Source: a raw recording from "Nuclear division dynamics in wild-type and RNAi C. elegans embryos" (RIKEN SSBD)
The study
A collection of 3D time-lapse DIC recordings of early C. elegans embryos, either wild type (N2) or with one gene silenced by RNAi, made to measure nuclear division dynamics.

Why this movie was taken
It is one recording of the collection, an embryo after RNAi of mev-1 (T07C4.7); the other recordings listed with it are wild type. It was not chosen for what it shows and may be uneventful. Imaging is label-free DIC, so there are no markers and grey levels reflect optical relief, not a molecule. The six panels are six focal planes of the same embryo, 3.5 µm apart, in reading order; a nucleus can pass from one panel to the next. Scale 0.158 µm per pixel. 180 frames, 40 s apart, 0 to 119.3 min; time since fertilisation is not recorded and anterior is not marked. Frames were shrunk and each divided by its median brightness, so overall brightness cannot be compared over time. 27 frames are missing and appear black. How well the RNAi worked is not stated, and this is a single embryo.

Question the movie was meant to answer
In an embryo after mev-1 RNAi, when and where do nuclei and cells divide, if they do, and does anything differ from wild type?

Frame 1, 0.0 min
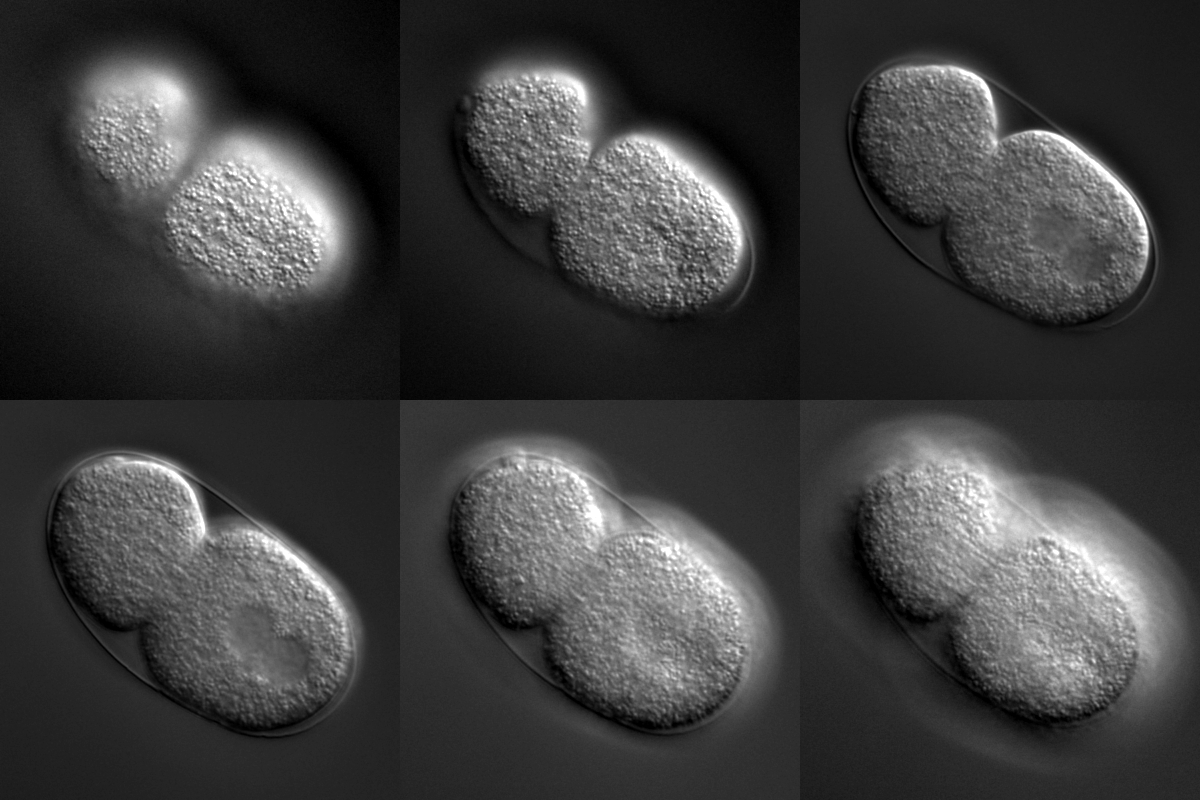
This is an early C. elegans embryo inside its eggshell, its cytoplasm packed with yolk granules that nuclei and spindles displace, so they show in DIC as smooth patches. Normally the sperm centrosome polarises the zygote: cortical actomyosin flows toward the future anterior and a transient pseudocleavage furrow forms and relaxes. The maternal pronucleus migrates to the paternal one, and an asymmetric first division yields a larger anterior AB and a smaller posterior P1. mev-1 encodes the cytochrome b subunit of succinate dehydrogenase (complex II), so the RNAi asks whether weakened respiration, or the oxidative stress it may cause, alters division timing or position. Maternal protein or incomplete knockdown could hide an effect.

The embryo is most likely a zygote at strong pseudocleavage, with its pronuclei already together. A deep furrow pinches it into two lobes, but granular cytoplasm seems to continue through the neck. Only the larger lobe holds nuclei: two smooth discs, each roughly 8–9 µm across, touch in the third and fourth planes and lie one behind the other along the long axis. In wild type the pronuclei meet in the posterior half (PMC5838244), so that lobe is the likely posterior; a small body at the opposite end may be a polar body. A finishing first cytokinesis is less likely, because the smaller lobe shows no nucleus in any plane. Relaxation of the furrow would settle it.

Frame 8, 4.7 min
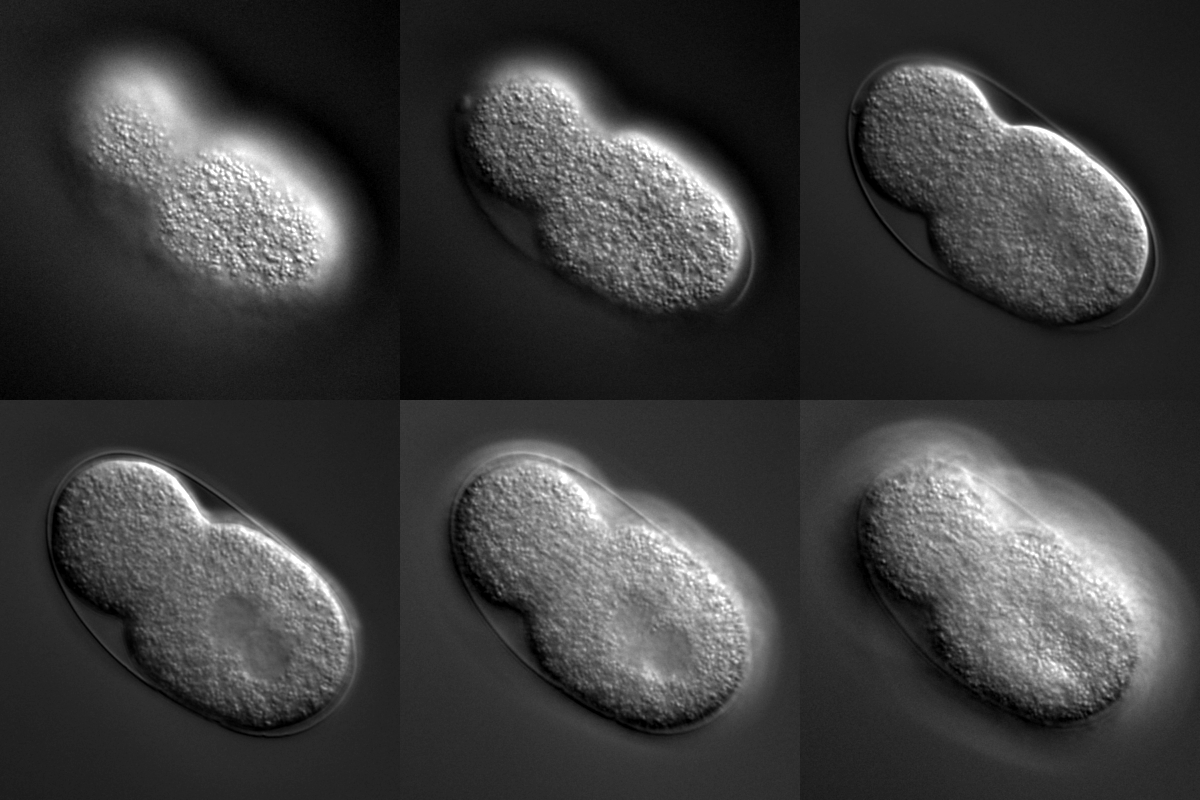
The zygote is relaxing its pseudocleavage furrow: the neck between the lobes widens steadily, from about 9 to 13 µm in one upper plane, and granular cytoplasm now runs through it unbroken. A finishing cytokinesis would have sealed instead, so this confirms a single cell that has not yet divided. Cortical actomyosin tension is probably falling as the polarising flow ends, although a deep notch remains on both sides.

The joined pronuclei shift about 3 µm toward the cell centre and move deeper, fading from the third plane and becoming clear in the fifth. They stay side by side as two touching discs. In wild type, dynein pulling on microtubules centres and rotates this complex before mitosis. This shift fits the start of centration and supports the larger lobe as posterior, though rotation is not yet evident. No spindle is visible, and nothing here points to a mev-1 effect.

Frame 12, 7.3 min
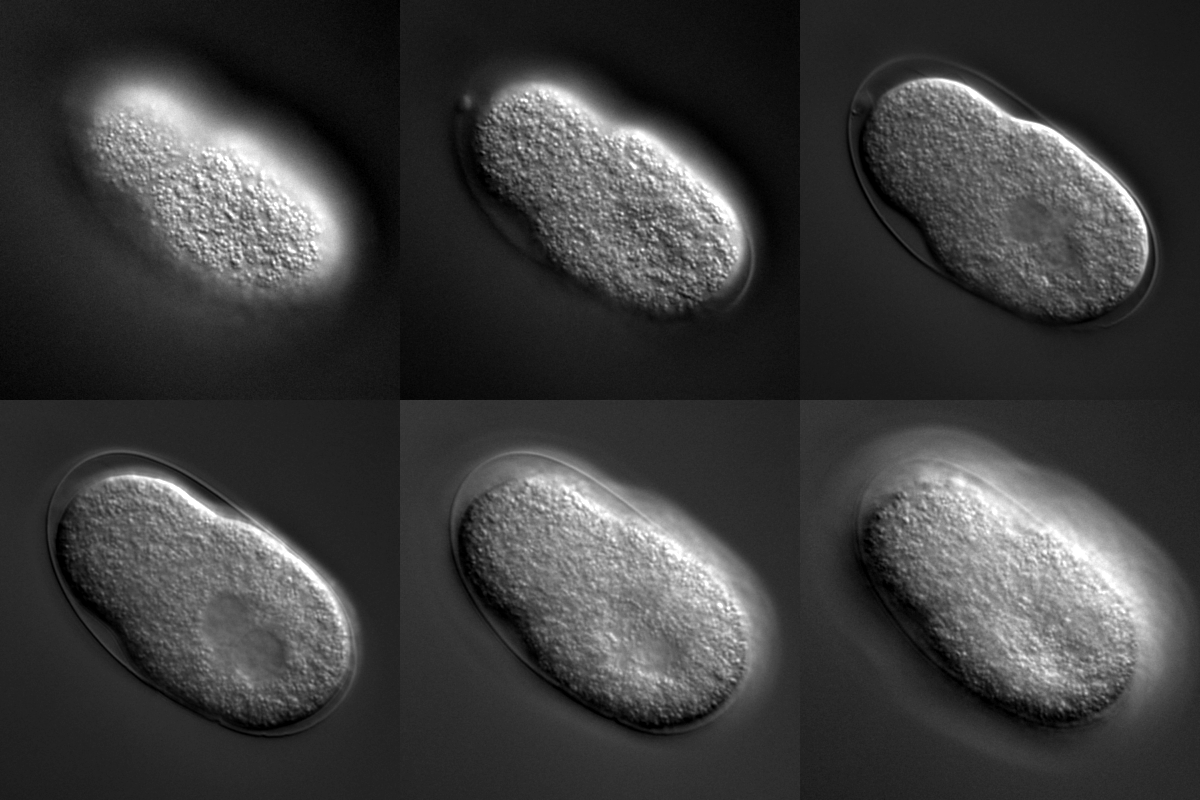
The zygote has almost finished relaxing its pseudocleavage while its two pronuclei sit pressed together. The waist widens from about 14 to 20 µm in the third plane, leaving shallow notches, and the smaller lobe rounds back from the eggshell. Cortical actomyosin tension at the furrow is probably largely released, and cytoplasm redistributes through the open neck.

The two pronuclei, in contact since the recording began, are sharpest at 6.0 min, when a distinct cleft separates them. The pair shifts only about 1 µm toward the cell centre, but it fades from the fifth plane and reappears in the third, so the earlier deepening has reversed. The discs still lie one behind the other, roughly along the long axis. In wild type, centrosomes flank the junction at this stage, so the complex probably has yet to rotate and align the spindle axis. The pronuclei stay distinct and no spindle is visible; nothing departs clearly from wild type.

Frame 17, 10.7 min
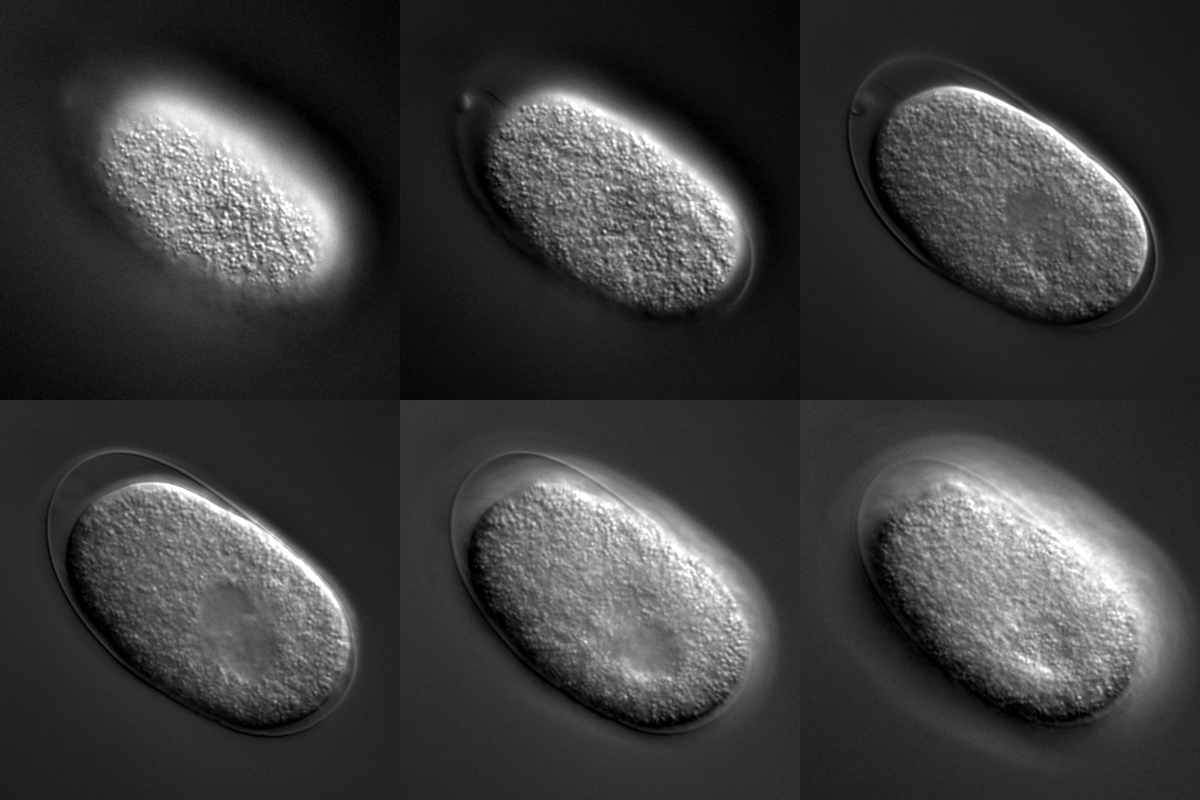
The zygote has finished relaxing its pseudocleavage and is again one smooth ovoid, with its two pronuclei still intact. Only a shallow dent survives at 9.3 min, and by 10.7 min the waist is gone. The cortex has probably lost its local contractile band and evened out its tension. As it rounds up, the cell draws back about 2–3 µm from the eggshell at the presumed anterior pole, leaving the polar-body-like object in the gap.

The pronuclear pair barely moves within the eggshell and remains somewhat posterior, so much of its apparent centring now comes from the anterior cortex pulling back. The pair may be turning: the line joining the discs lay near the long axis and now looks oblique, with one pronucleus shallower and the other clearer in the fifth plane. That would fit dynein-driven rotation of the centrosome axis, but the centrosomes are not resolved. Without a visible spindle, mitosis has not clearly begun, and nothing departs clearly from wild type.

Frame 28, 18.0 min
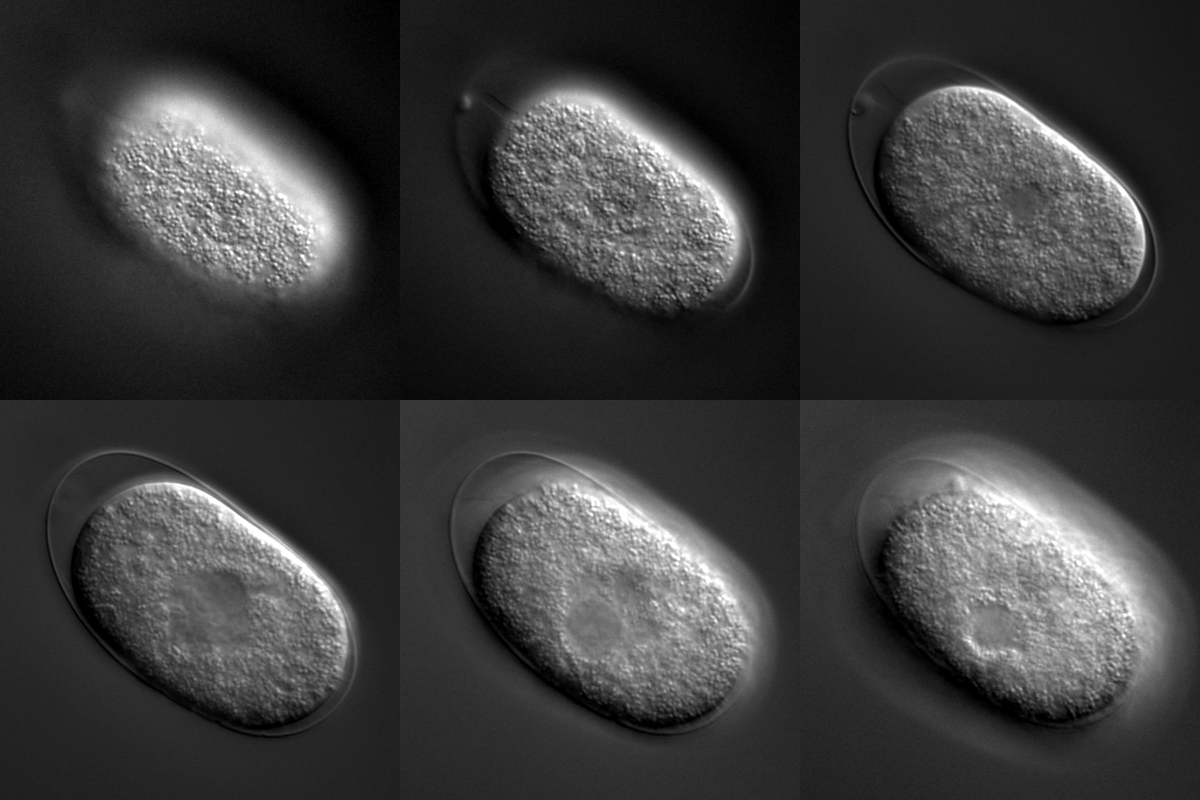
The zygote is centring its pronuclear pair and turning it into position for the first division. The pair moves about 4–5 µm toward the presumed anterior and reaches roughly mid-cell by 18.0 min, while the anterior cortex draws back only another 1–2 µm, so most of this is real centration. The line joining the pronuclei, oblique at 10.7 min, now runs across the long axis and tilts in depth: one pronucleus lies in the third and fourth planes, and the other has sunk into the fifth and sixth, most clearly from 16.7 min.

In wild type, centrosomes flank the pronuclear junction, so this turn probably brings their unseen axis close to the long axis, with dynein pulling on astral microtubules.

Both pronuclei remain smooth and sharply bounded without a spindle, so nuclear envelope breakdown is not evident. The pair has needed at least 18 min to centre, moving about 0.5 µm per minute. In two wild-type recordings of this collection that open with the pair still off-centre, it reaches mid-cell in about 2 min. Centration is therefore slow here although its path looks normal; temperature is unstated and one embryo cannot implicate mev-1.

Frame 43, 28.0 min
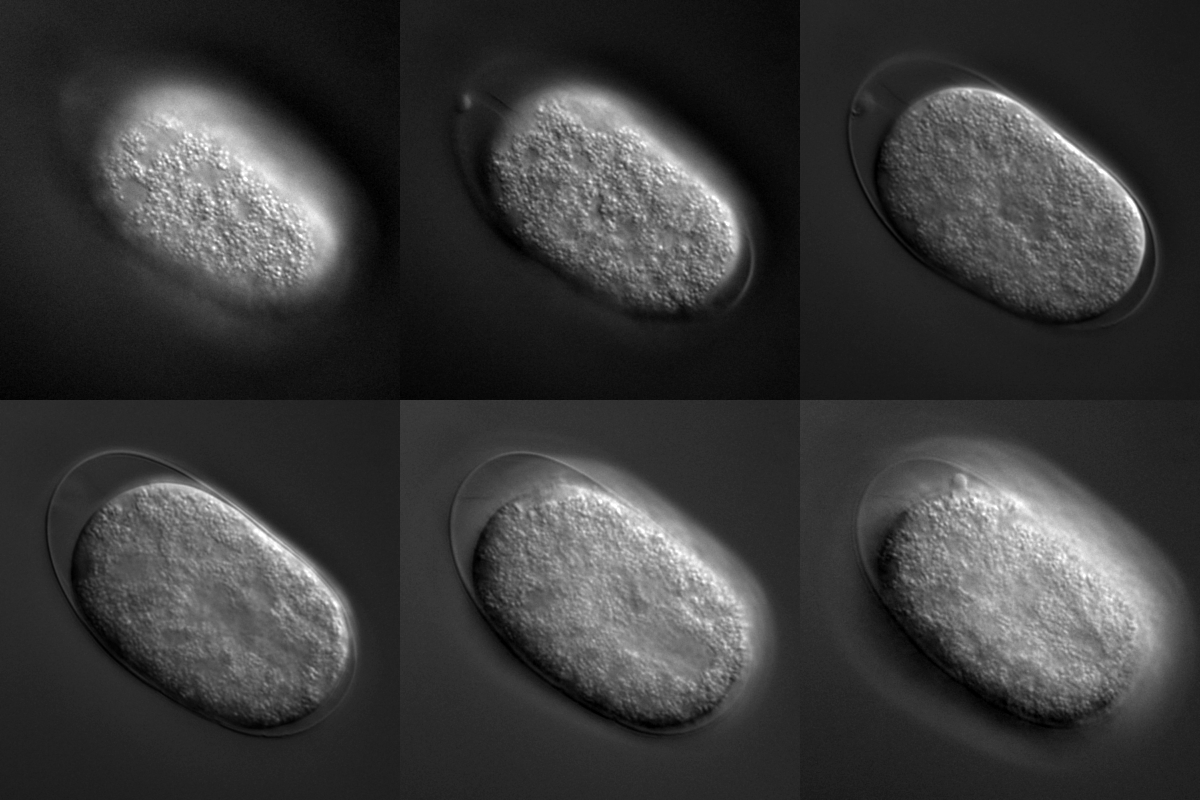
The zygote has entered mitosis: its pronuclei have lost their boundaries and a spindle is probably replacing them. The pair first shifts to shallower planes, with the deep pronucleus gone from the sixth plane by 21.3 min. Both discs blur around 22.7 min, and no sharply bounded nucleus remains in any plane by 26.7 min, so nuclear envelope breakdown probably falls near 22–25 min.

By 28.0 min, yolk-poor cytoplasm forms a zone that starts near the cell centre and stretches along the long axis into the presumed posterior half, most clearly in the fifth plane. That fits a spindle and asters excluding granules, perhaps pulled posteriorly by stronger cortical dynein there, as in wild type. Spindle poles and chromosomes are not resolved, so metaphase cannot be told from early anaphase.

No cleavage furrow has formed. At least 22–25 min separate pronuclear contact from breakdown. In two wild-type recordings that open with the joined pair still off-centre, breakdown follows within about 4 min. Prophase is thus clearly slow, but temperature or imaging stress could explain it as well as mev-1 loss.

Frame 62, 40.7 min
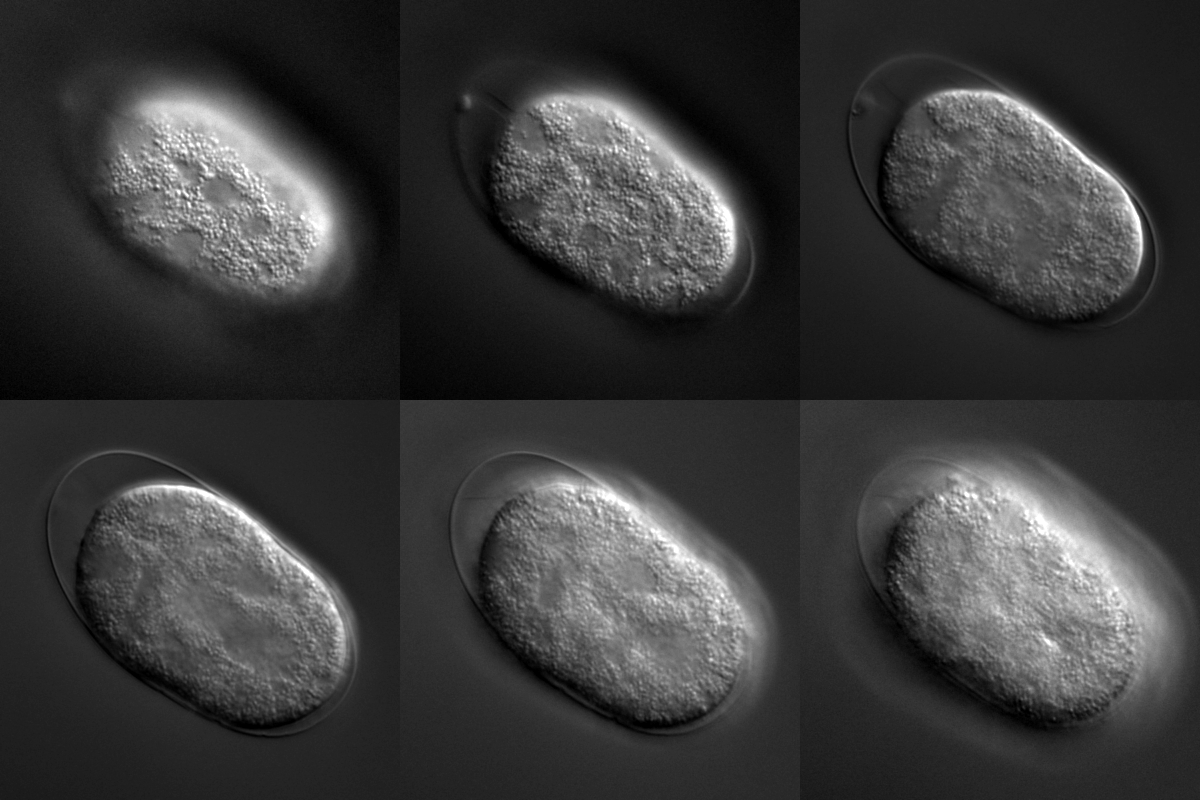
The zygote stays a single cell in a prolonged mitosis, well past the point when it should have divided. Some 16–19 min after nuclear envelope breakdown no furrow crosses it, whereas wild-type embryos start to furrow about 4 min after breakdown (PMC11022077). Only isolated frames are missing here, so a furrow that formed and relaxed unseen is unlikely.

The cytoplasm is far from idle. In the posterior half, granules rearrange between frames more than they did before mitosis, and the clear zone keeps changing shape: elongated near 28–29 min, broken into patches at 30–33 min, rounded and roughly 10 µm across near 38 min, then drawn out again along the long axis by 40–41 min. A spindle or asters being pulled about but not completing anaphase would explain this, though neither is resolved.

Yolk granules are also separating from clear cytoplasm. From about 30 min smooth patches appear in the two shallowest planes, then enlarge near the cortex. Their irregular, weakly bounded outlines argue against well-formed nuclei.

Energy shortage from mev-1 loss could slow chromosome attachment or anaphase, but photodamage, mounting stress or an already sick embryo could do the same, and this one recording cannot separate them.

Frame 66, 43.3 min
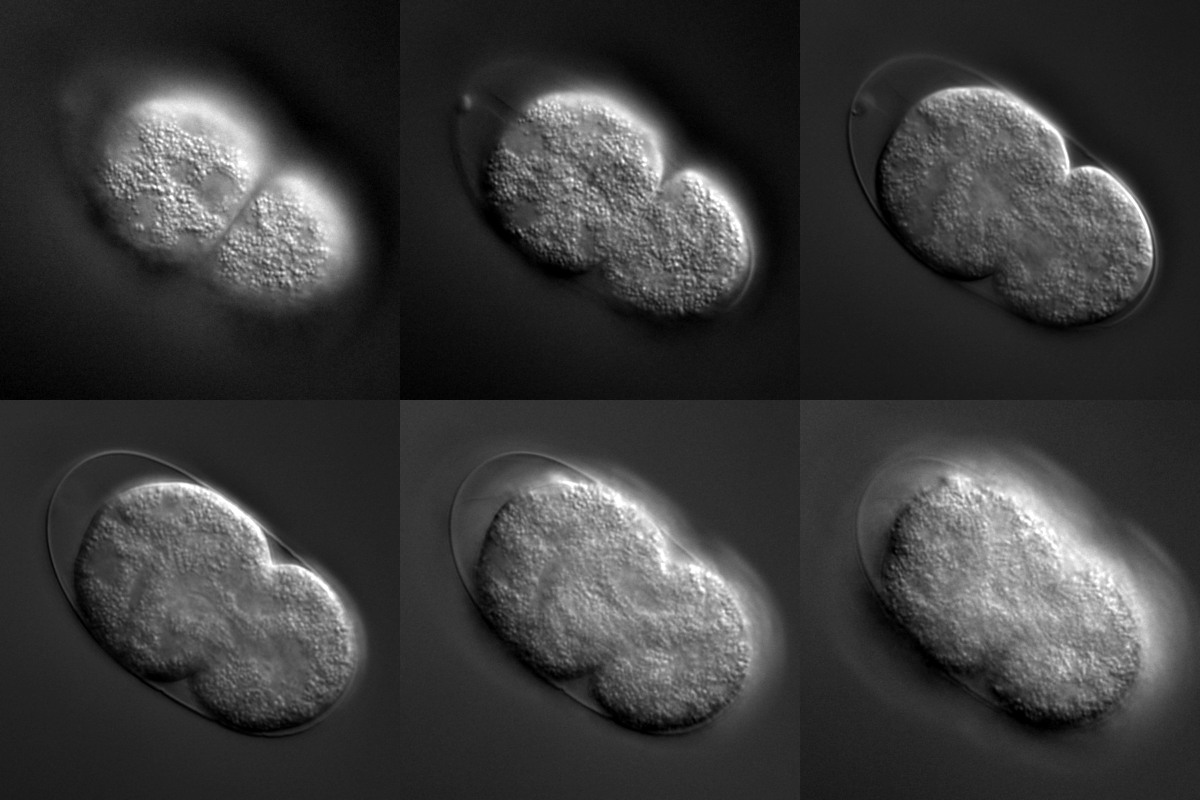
The zygote is now cleaving, ending a mitosis that was delayed rather than arrested. No furrow exists at 40.7 min. By 42.7 min a contractile furrow notches both flanks, and at 43.3 min a membrane boundary crosses the whole shallowest plane. The neck is still about 17 µm wide in the third plane, and the sixth is only weakly indented, so cytokinesis is incomplete. It may be advancing mainly from the shallow side; one-sided closure is common in wild-type zygotes.

Yolk-poor cytoplasm runs through the neck in the fourth and fifth planes, probably an anaphase spindle whose midzone and asters triggered RhoA and actomyosin contraction. Chromosomes and reforming nuclei are not resolved. The furrow lies toward the presumed posterior, leaving a larger prospective AB and smaller P1, as normal polarity predicts. The posterior lobe now presses against the eggshell as the cell lengthens.

Furrowing began about 16–20 min after apparent envelope breakdown; in the four wild-type recordings of this collection it follows within about 2–3 min of the nucleus losing its outline. Timing is therefore abnormal while geometry looks normal. The furrow could still regress.

